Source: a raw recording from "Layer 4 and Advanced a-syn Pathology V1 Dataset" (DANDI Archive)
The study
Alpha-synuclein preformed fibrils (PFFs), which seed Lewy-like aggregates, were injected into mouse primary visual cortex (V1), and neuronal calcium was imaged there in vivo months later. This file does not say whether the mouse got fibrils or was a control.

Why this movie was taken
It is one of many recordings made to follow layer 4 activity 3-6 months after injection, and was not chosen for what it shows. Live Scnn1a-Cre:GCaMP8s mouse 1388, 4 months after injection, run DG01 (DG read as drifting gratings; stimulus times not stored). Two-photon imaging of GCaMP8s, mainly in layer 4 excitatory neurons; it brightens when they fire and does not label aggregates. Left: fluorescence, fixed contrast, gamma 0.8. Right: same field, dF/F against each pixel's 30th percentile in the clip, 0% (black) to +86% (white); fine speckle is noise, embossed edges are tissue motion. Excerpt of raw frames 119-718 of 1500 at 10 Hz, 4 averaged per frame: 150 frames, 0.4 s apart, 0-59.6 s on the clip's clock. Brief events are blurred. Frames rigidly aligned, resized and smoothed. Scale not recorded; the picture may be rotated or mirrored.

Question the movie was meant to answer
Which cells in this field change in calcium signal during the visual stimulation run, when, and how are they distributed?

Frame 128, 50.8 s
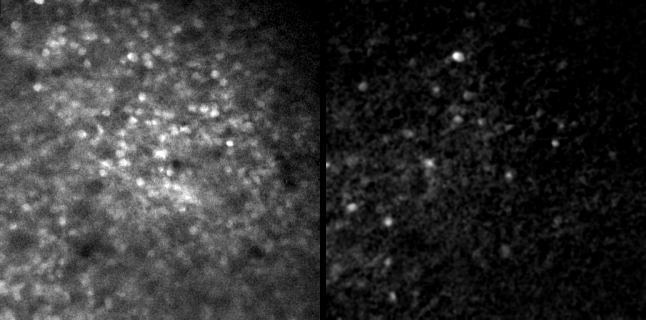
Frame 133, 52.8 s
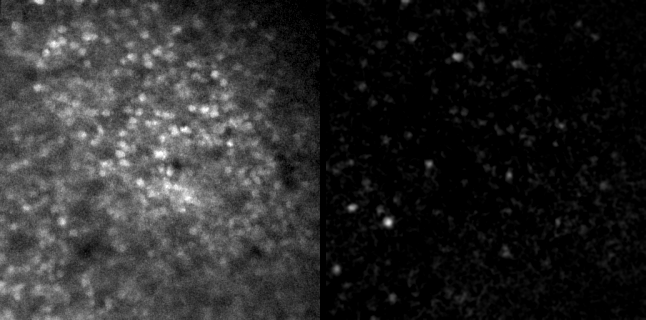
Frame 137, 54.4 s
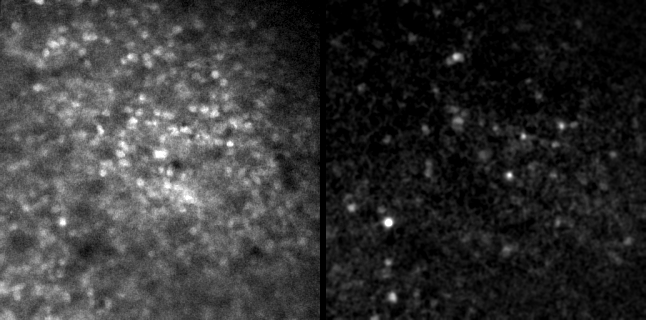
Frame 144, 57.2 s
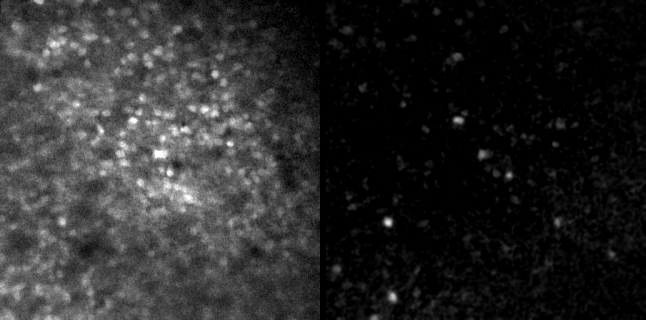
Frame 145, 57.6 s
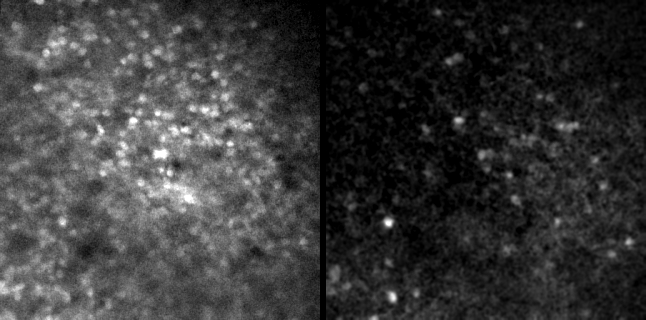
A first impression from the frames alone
One upper cell rebursts about every 4 s late in the clip. From the notes and sheets, this soma peaks near 50.8 s, is weak by 52.8 s, peaks again near 54.8 s, is dim at 57.2 s and is bright again near 58.8-59.6 s. The approximate 4 s spacing equals the haze period reported for other grating runs of this dataset, although that rhythm is weak in this clip's haze. A single cell locked to the stimulus cycle could reveal the grating schedule better than the haze. The cell also appears little active before about 42 s, then stays engaged, so its gain may have changed. Three peaks are few, and an earlier peak near 45.6 s does not fit the interval exactly.

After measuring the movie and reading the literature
One visual cell brightens every four seconds
One nerve cell in the mouse visual cortex turns active about 42 s into the clip and later brightens three times about four seconds apart; the field as a whole carries a four-second rhythm, probably from the visual stimulus, but three bursts in one cell are too few to show that this cell follows it.

What is seen: one soma in the upper part of this field is nearly quiet for 41 s, then rises to a raised level that lasts to the end of the clip. On that level ride three bursts, at 51.6, 54.8 and 58.8 s, each 75-89% above baseline after division by the surrounding tissue. The peaks are unevenly spaced (3.3 and 4.1 s), but the rises, at 50.3, 54.35 and 58.35 s, are almost exactly 4 s apart. The bursts survive in never-saturated pixels and are not explained by haze or motion.

The single-cell locking claim cannot be established here. Stimulus times, running and the full raw recording are unavailable. The cell's agreement in 0.25 Hz phase between halves of the clip barely passes against 52 control frequencies, and fails once local haze is regressed out. Its rises near 41.5 and 45 s miss the 4 s grid, and all rises folded at 4 s are not significant. Equally regular windows occur in 18 of 141 active cells here and in 14 of 150 cells without a grating. I put stimulus locking of these bursts at about 50%.

The field rhythm is firmer. In 5 of 5 grating clips from three mice the haze runs at 0.245-0.255 Hz, and in 0 of 1 spontaneous clip. In this clip 26 of 150 somata keep a 0.25 Hz phase better than at every control frequency, 18 of 150 after haze regression, against 6 of 150 non-soma positions and 1 of 150 somata in the spontaneous clip. The strength varies: it is weak at 3 months (11 of 150, no more than the 12 of 150 non-soma positions), and in mouse 1389 regression leaves the mean within the control range. A 4 s stimulus cycle is the natural, but inferred, cause. Monitor light leak is an unlikely main source, since the rhythm grows with tissue brightness. The claim that this cell would reveal the schedule better than the haze is not supported: it ranks 16th-18th of 150.

Processing could matter in three ways. Averaging four raw frames blurs onset times to 0.4 s, and could alias a fast signal, though a shared 0.25 Hz line in every grating clip makes that unlikely. The 60 s excerpt ends just after the third burst, so continuation is unseen. The right panel's baseline and smoothing do not create the bursts, which are present in the left panel.

The step at 42 s is real, 2nd of 150; its cause is untested. Running is a known cause of increased responses in V1 (PMC5030095), and grating drive of layer 4 is established (PMC7092962). Nothing ties this to alpha-synuclein. Nothing new is left beyond one cell's unexplained step.

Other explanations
1. Irregular bursting in an up-state that happened to be near 4 s: about 43%. For: three events; equally good 0.2-0.3 Hz fits occur in active 9.6 s windows in 18 of 141 cells here and 14 of 150 cells of the spontaneous clip; the target's locking does not survive haze regression. Against: similar phase before and after 42 s.
2. Haze leaking into the soma: under 3% for the bursts themselves (haze swing 1.7%; bursts 40-60 points above troughs). It may however account for part of the weak full-clip 0.25 Hz phase agreement.
3. Motion, focus or brightness artefact: under 2%. Shifts within 0.3 px, poor correlation, median r with other ROIs -0.06.
4. Monitor light leaking into the detector as the source of the field rhythm: unlikely. The 0.25 Hz amplitude grows with tissue brightness in every grating clip (0.83 to 4.51 units from the dimmest to brightest tenth here), whereas a leak would be equal everywhere. Growth is less than proportional at the bright end, so a small leak is not excluded. It could not make one soma burst.
5. Fibril-driven rhythmic bursting: under 2%, untestable; the mouse's group is unknown.

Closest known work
Nearest: PMC7092962 (opened passages). Same: drifting gratings drive nearly all layer 4 cells in mouse V1 (mean preferred response 28.9% dF/F). Differs: 6.5 s stimuli with 13 s blanks and known timing. What is left as new: nothing established, only one cell's unexplained step.
PMC5030095 (opened passages): locomotion raises grating responses in V1 layer 2/3, with no significant difference in layer 4. Same: a known cause of sudden increases. Differs: running was measured.
PMC6971207 (opened passages): Scnn1a-Cre layer 4 responses to grating blocks. Same: cell type. Differs: phase-reversing stimuli, responses decline.
PMC9481246 (opened passages): behavioural state modulates repeated visual responses. Differs: other recordings, population measure.
PMC8643497 (opened passages): striatal fibrils raise layer 2/3 somatosensory activity. Differs: area, layer, no stimulus cycle.
PMC8397750 (abstract only): V1 gain varies across weeks.

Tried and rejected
Saturation, local motion and haze as the cause of the bursts. Folding all rises at 4 s: not significant. Power at 0.25 Hz against control frequencies: no unique peak. Haze-regressed locking of the target: fails. Light leak as source of the field rhythm: amplitude follows brightness. Population onset rate as a clock: clear only in 1 other grating clip, mouse 1780. Refinding the cell in the same mouse's clips: local match 0.24 with many equal alternatives, so its flat trace there was discarded. Failed scripts: 11, part of 24, 31; rerun as 14, 28, 32.

